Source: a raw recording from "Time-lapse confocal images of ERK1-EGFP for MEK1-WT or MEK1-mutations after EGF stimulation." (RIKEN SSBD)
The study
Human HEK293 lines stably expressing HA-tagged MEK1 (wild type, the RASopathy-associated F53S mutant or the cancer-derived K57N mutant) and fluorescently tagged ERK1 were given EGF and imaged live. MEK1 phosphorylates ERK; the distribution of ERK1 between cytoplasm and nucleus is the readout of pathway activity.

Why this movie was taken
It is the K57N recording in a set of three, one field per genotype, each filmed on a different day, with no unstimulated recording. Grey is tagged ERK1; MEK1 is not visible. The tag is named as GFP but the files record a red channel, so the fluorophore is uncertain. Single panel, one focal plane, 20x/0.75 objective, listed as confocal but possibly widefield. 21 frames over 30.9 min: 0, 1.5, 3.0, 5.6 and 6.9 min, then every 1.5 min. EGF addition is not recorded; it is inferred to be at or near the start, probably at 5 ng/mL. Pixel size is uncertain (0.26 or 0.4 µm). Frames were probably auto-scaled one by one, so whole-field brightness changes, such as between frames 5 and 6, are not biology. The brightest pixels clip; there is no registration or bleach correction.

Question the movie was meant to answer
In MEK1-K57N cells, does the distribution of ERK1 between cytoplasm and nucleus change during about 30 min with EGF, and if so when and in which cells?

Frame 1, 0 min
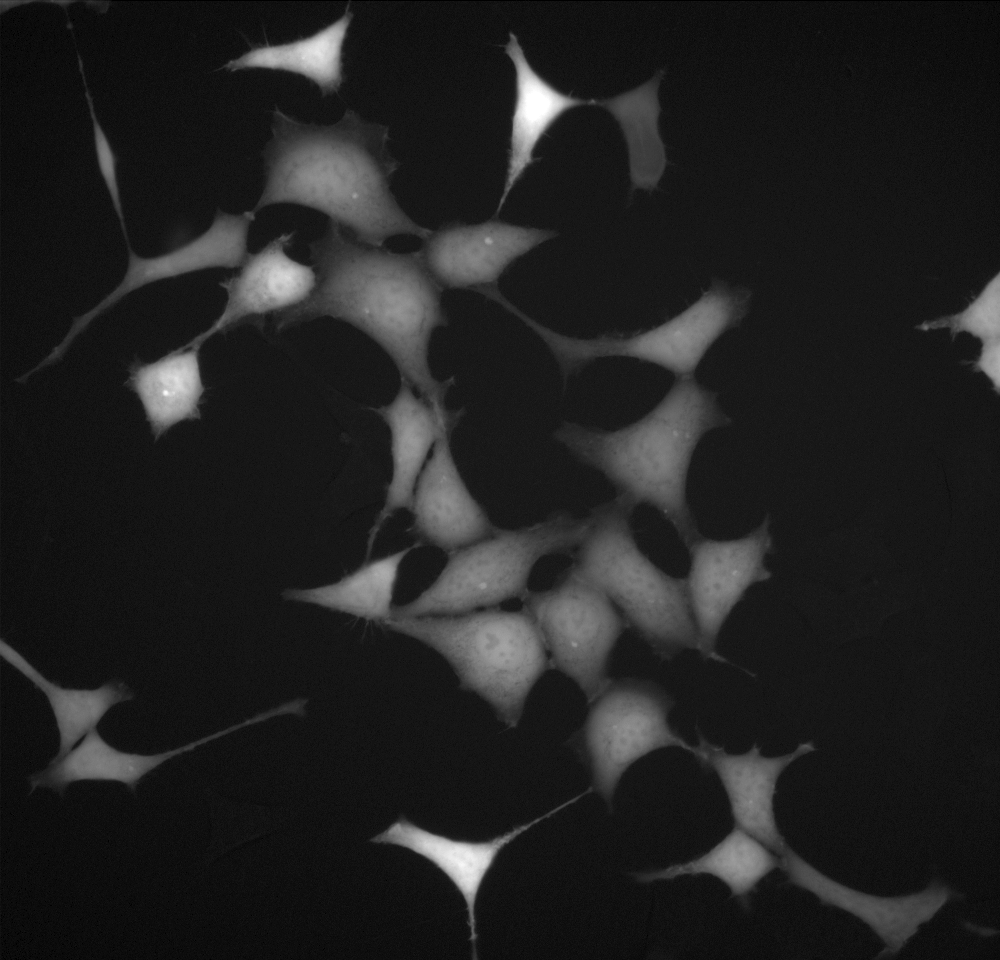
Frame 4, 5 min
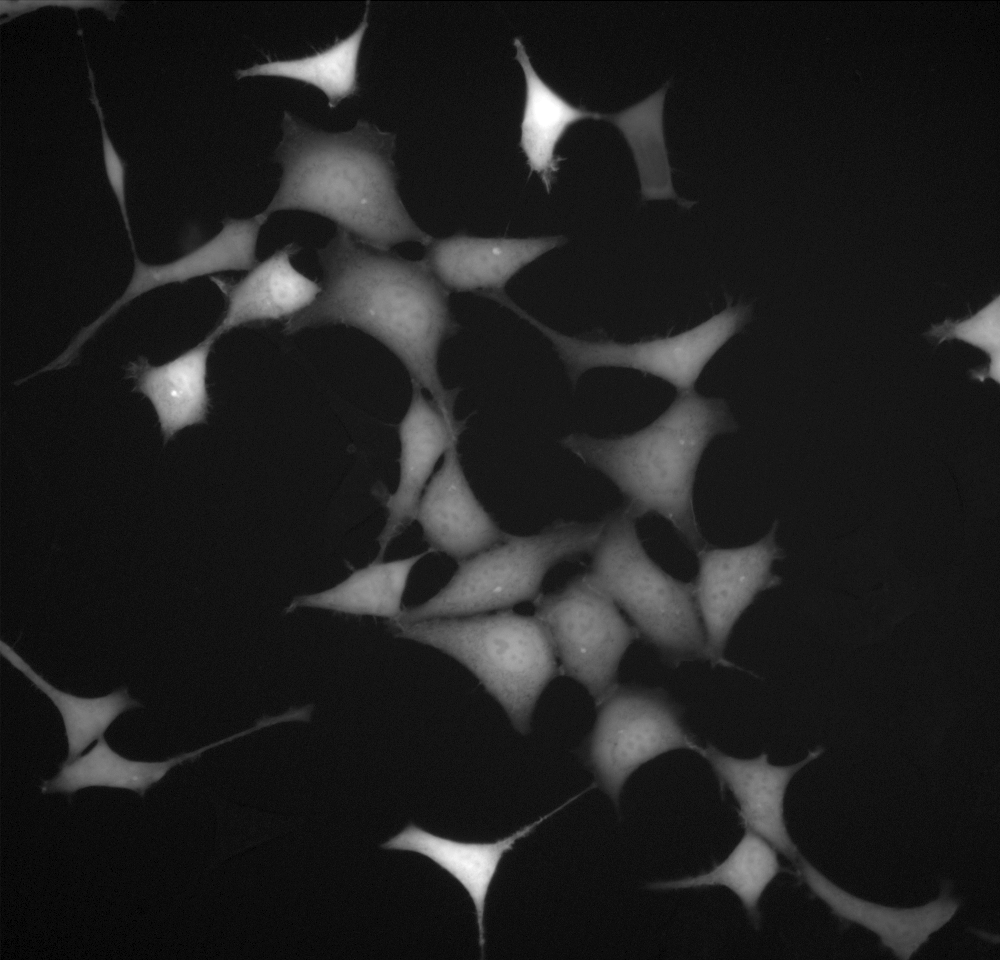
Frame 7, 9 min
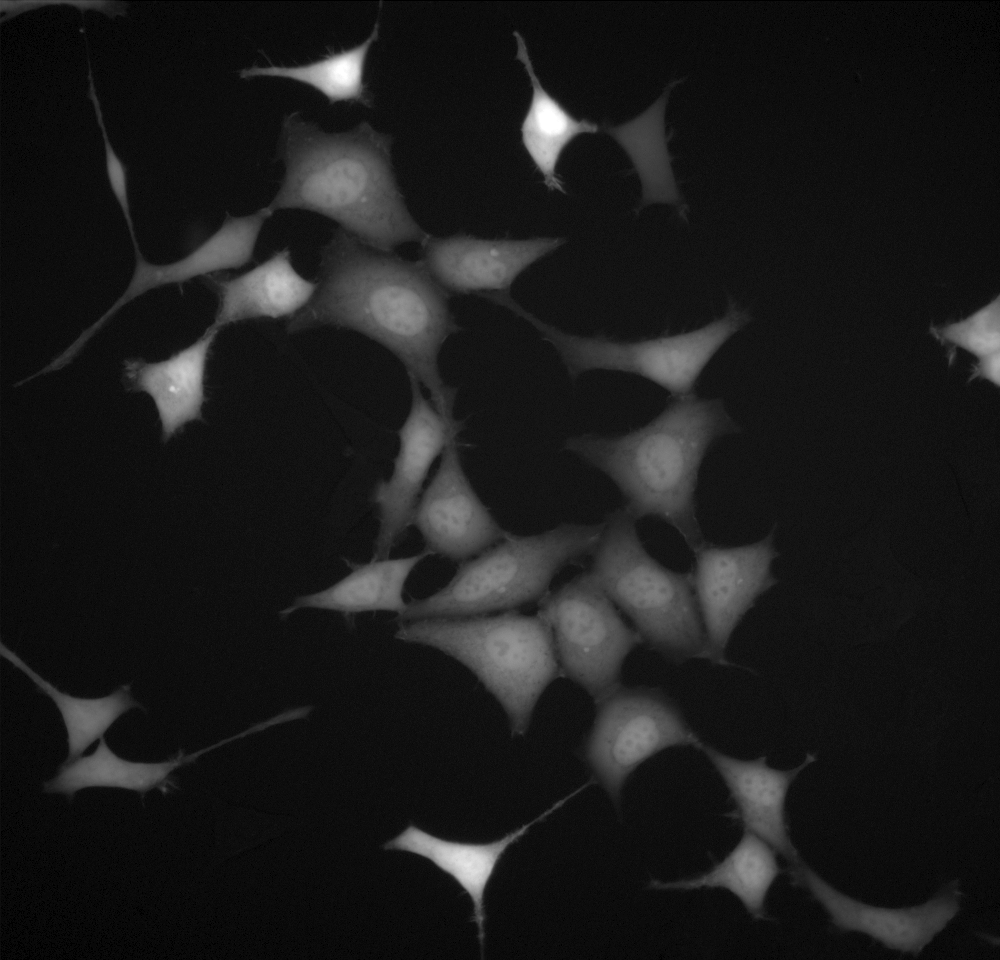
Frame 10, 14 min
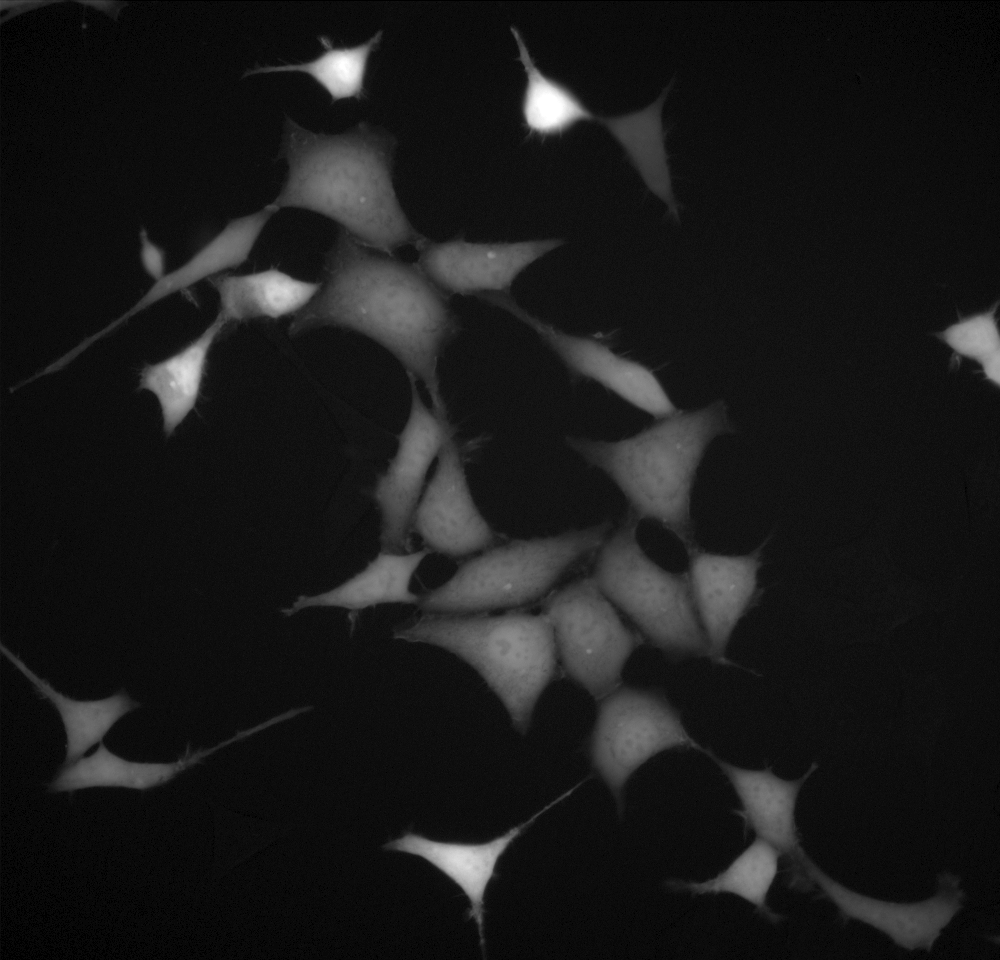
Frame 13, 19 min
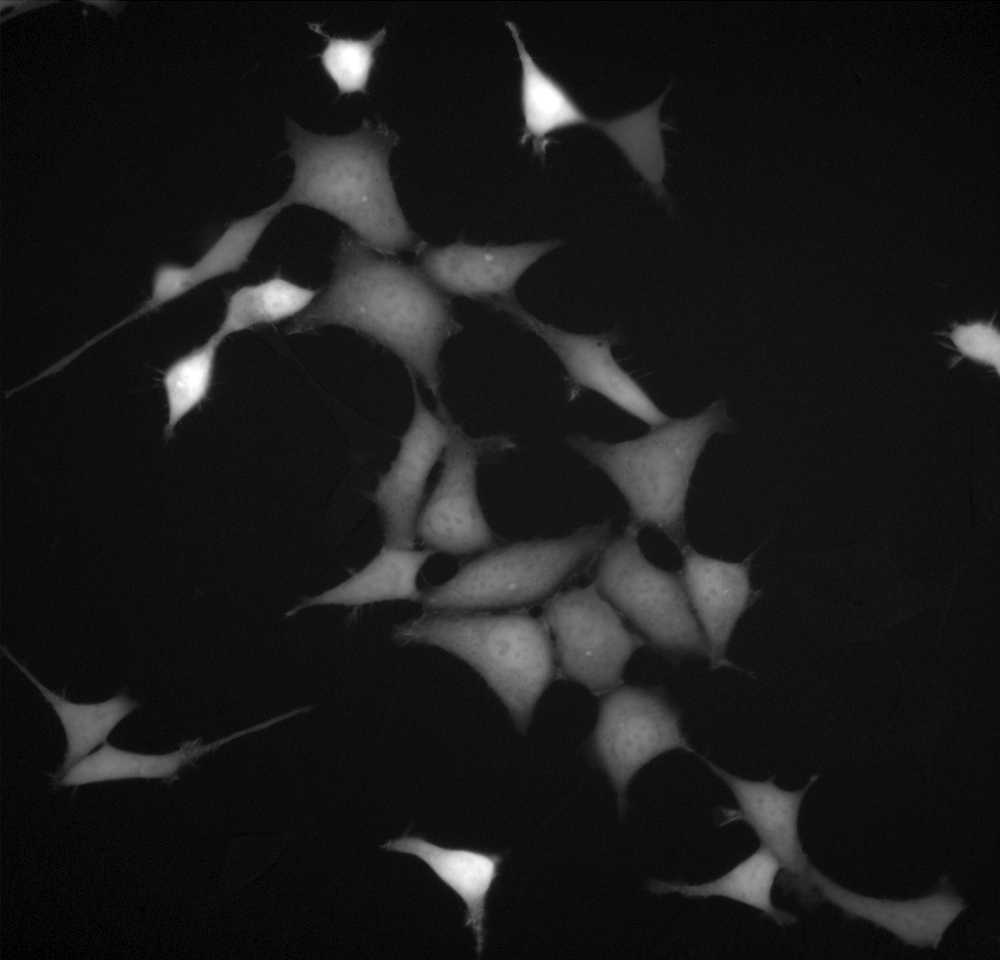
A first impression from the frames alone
ERK1 makes one brief, near-synchronous nuclear pulse despite the activating MEK1 mutation, then returns to parity. Frames: nuclei are faint at 6.9 min, stand out as brighter ovals at 8.4 and 9.9 min, fade sharply by 11.4 and almost merge with cytoplasm by 12.9. Onset and exit each take about one frame interval and are shared by most readable cells. Knowledge: K57N raises basal MEK phosphorylation but remains RAF-responsive. Inference: EGF still drives a step above baseline and localisation adapts within minutes, so K57N alone does not lock ERK1 in the nucleus. Feedback on the input, phosphatases, or nuclear export by MEK could each end it.

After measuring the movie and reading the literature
Brief EGF nuclear ERK pulse in K57N cells
In 12 of 13 measured cells carrying a cancer version of MEK1, the signalling protein ERK1 moved further into the nucleus for about three to four minutes and then back, as the group that made the movie already reported; one cell clearly did it a second time.

No vehicle control, logged EGF addition, z-stack, replicate K57N field or inhibitor exists, so cause and mechanism are untested here. What is seen is a redistribution of ERK1.

MEK1-K57N cells begin with ERK1 about as bright over the nucleus as around it. At 8.4 min nuclei abruptly stand out; by 11.4-12.9 min they have merged again. The median nucleus/ring ratio is 1.36 at frame 5, 1.77 at frame 6, 1.65, 1.38 and 1.33 at frame 9. Twelve of 13 scored cells rise by more than 10% in the same interval; J barely moves. All are below half-height by frame 9.

The word "one" is too strong. Cell F clearly pulses again at about 17 min, 1.27 to 1.59 and back to 1.21, with nucleus up and cytoplasm down. M (1.50) and I (1.38) may do so weakly, but they change shape. The population median returns to baseline; not every cell is simply silent afterwards.

Two measurements look adverse. The field dims by about 15% exactly at onset, and edges are very slightly sharpest at the pulse. The dimming outlasts the pulse and a ratio ignores gain. Simulated blur of up to 4 px, enough to collapse the edge index, barely changes the ratio; a true z shift remains untested. The data are a single plane, not a projection; gamma and 8-bit export could alter the size of the pulse, not its timed return.

Wild-type cells also respond (11 of 11), 8 of 11 briefly; F53S cells respond (12 of 12), none briefly. Brevity is therefore not peculiar to K57N; the high baseline is. One field per genotype, filmed on different days, supports no finer comparison.

The best explanation is an ordinary transient EGF response on a raised baseline. EGF as trigger is inferred: the only large field shift lies in the 3.0-5.6 min timestamp gap. The exit mechanism is unknown; fast ERK feedback is an analogy from HeLa. That K57N "remains RAF-responsive" is not shown: endogenous MEK could carry the pulse, and the paper finds Raf-1 S338 phosphorylation suppressed and P-ERK persistent.

The nearest paper is the source, PMC9279491, which states that in K57N cells "EGF treatment transiently augmented its nuclear localization" and plots the time course in Fig. 4d by its caption. Left as new are per-cell counts, a width of about 3-4.5 min, and one clear repeat pulse. The main finding is real and already reported.

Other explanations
1. Display auto-scaling (about 2%). Six separate regions dim to 0.84-0.85 at frame 6, coinciding with onset, which counts against the reading at first sight. But the dimming persists while N/C returns, and a ratio is insensitive to gain.
2. Focus change (about 4%). Edge sharpness is slightly highest at the pulse (1.336, 1.369, 1.339, 1.326 at frames 5-8), an adverse coincidence. Calibration: blur of sigma 1 px moves the index from 1.33 to 1.26, yet blur up to 4 px changes N/C only from 1.59 to 1.58-1.59 at frame 5 and 2.00 to 1.97 at frame 6. In-plane blur is not a real z shift, so focus is unlikely, not excluded. Cell F's later pulse while most cells stay flat also argues against it.
3. Mechanical or medium-addition response rather than EGF (about 6%). Not testable without a vehicle control.
4. Endogenous MEK1/2 carries the pulse over a K57N baseline, or K57N itself is boosted by Raf: both fit the leading explanation and are not separable.
5. Phosphatases, export or loss of input ending it: not distinguishable.

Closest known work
PMC9279491 (opened; nearest): same experiment and almost surely this movie; reports constitutive nuclear ERK plus a transient EGF increase in K57N. Left over here: per-cell counts, width of about 3-4.5 min, and a second pulse in one clear cell.
PMC3774369 (opened, passages): HeLa, transient EGF-driven ERK2-GFP translocation; rapid ERK feedback shapes it. No MEK mutant.
PMC6081382 (opened, passages): K57N and related MEK mutants in COS7/HeLa raise basal pERK, EGF still raises pERK to a WT-like maximum. Blots, not ERK localisation.
PMC4023404 (abstract only): transient growth-factor ERK translocation, live-cell.
PMC7498266 (abstract only): oncogene expression gives pulsatile or sustained ERK activity. PMC5206726 (abstract only): model of EGF-driven ERK pulses with period of an hour or longer, unlike the 9 min in cell F.

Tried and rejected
Auto-scaling: dimming persists, pulse does not. Focus: calibrated blur cannot move N/C, true z shift untested. Mask dependence: disk/annulus ratio without background subtraction gives 1.57 to 1.95, 1.86, 1.67, 1.59. Tracking: tiles checked; D excluded, I, M and N drift late. Field shift between frames 3 and 4: N/C flat across it. K57N-specific brevity: rejected, 8 of 11 WT cells also brief. Strictly single pulse in all cells: rejected by cell F. Projection or averaging: one focal plane, no projection stated; widefield blur mixes compartments and would dilute, not create, a timed ratio change. 8-bit export and gamma can distort ratio size, not its return. Crop does not touch the scored cells' timing, and 21 frames were kept of 21.

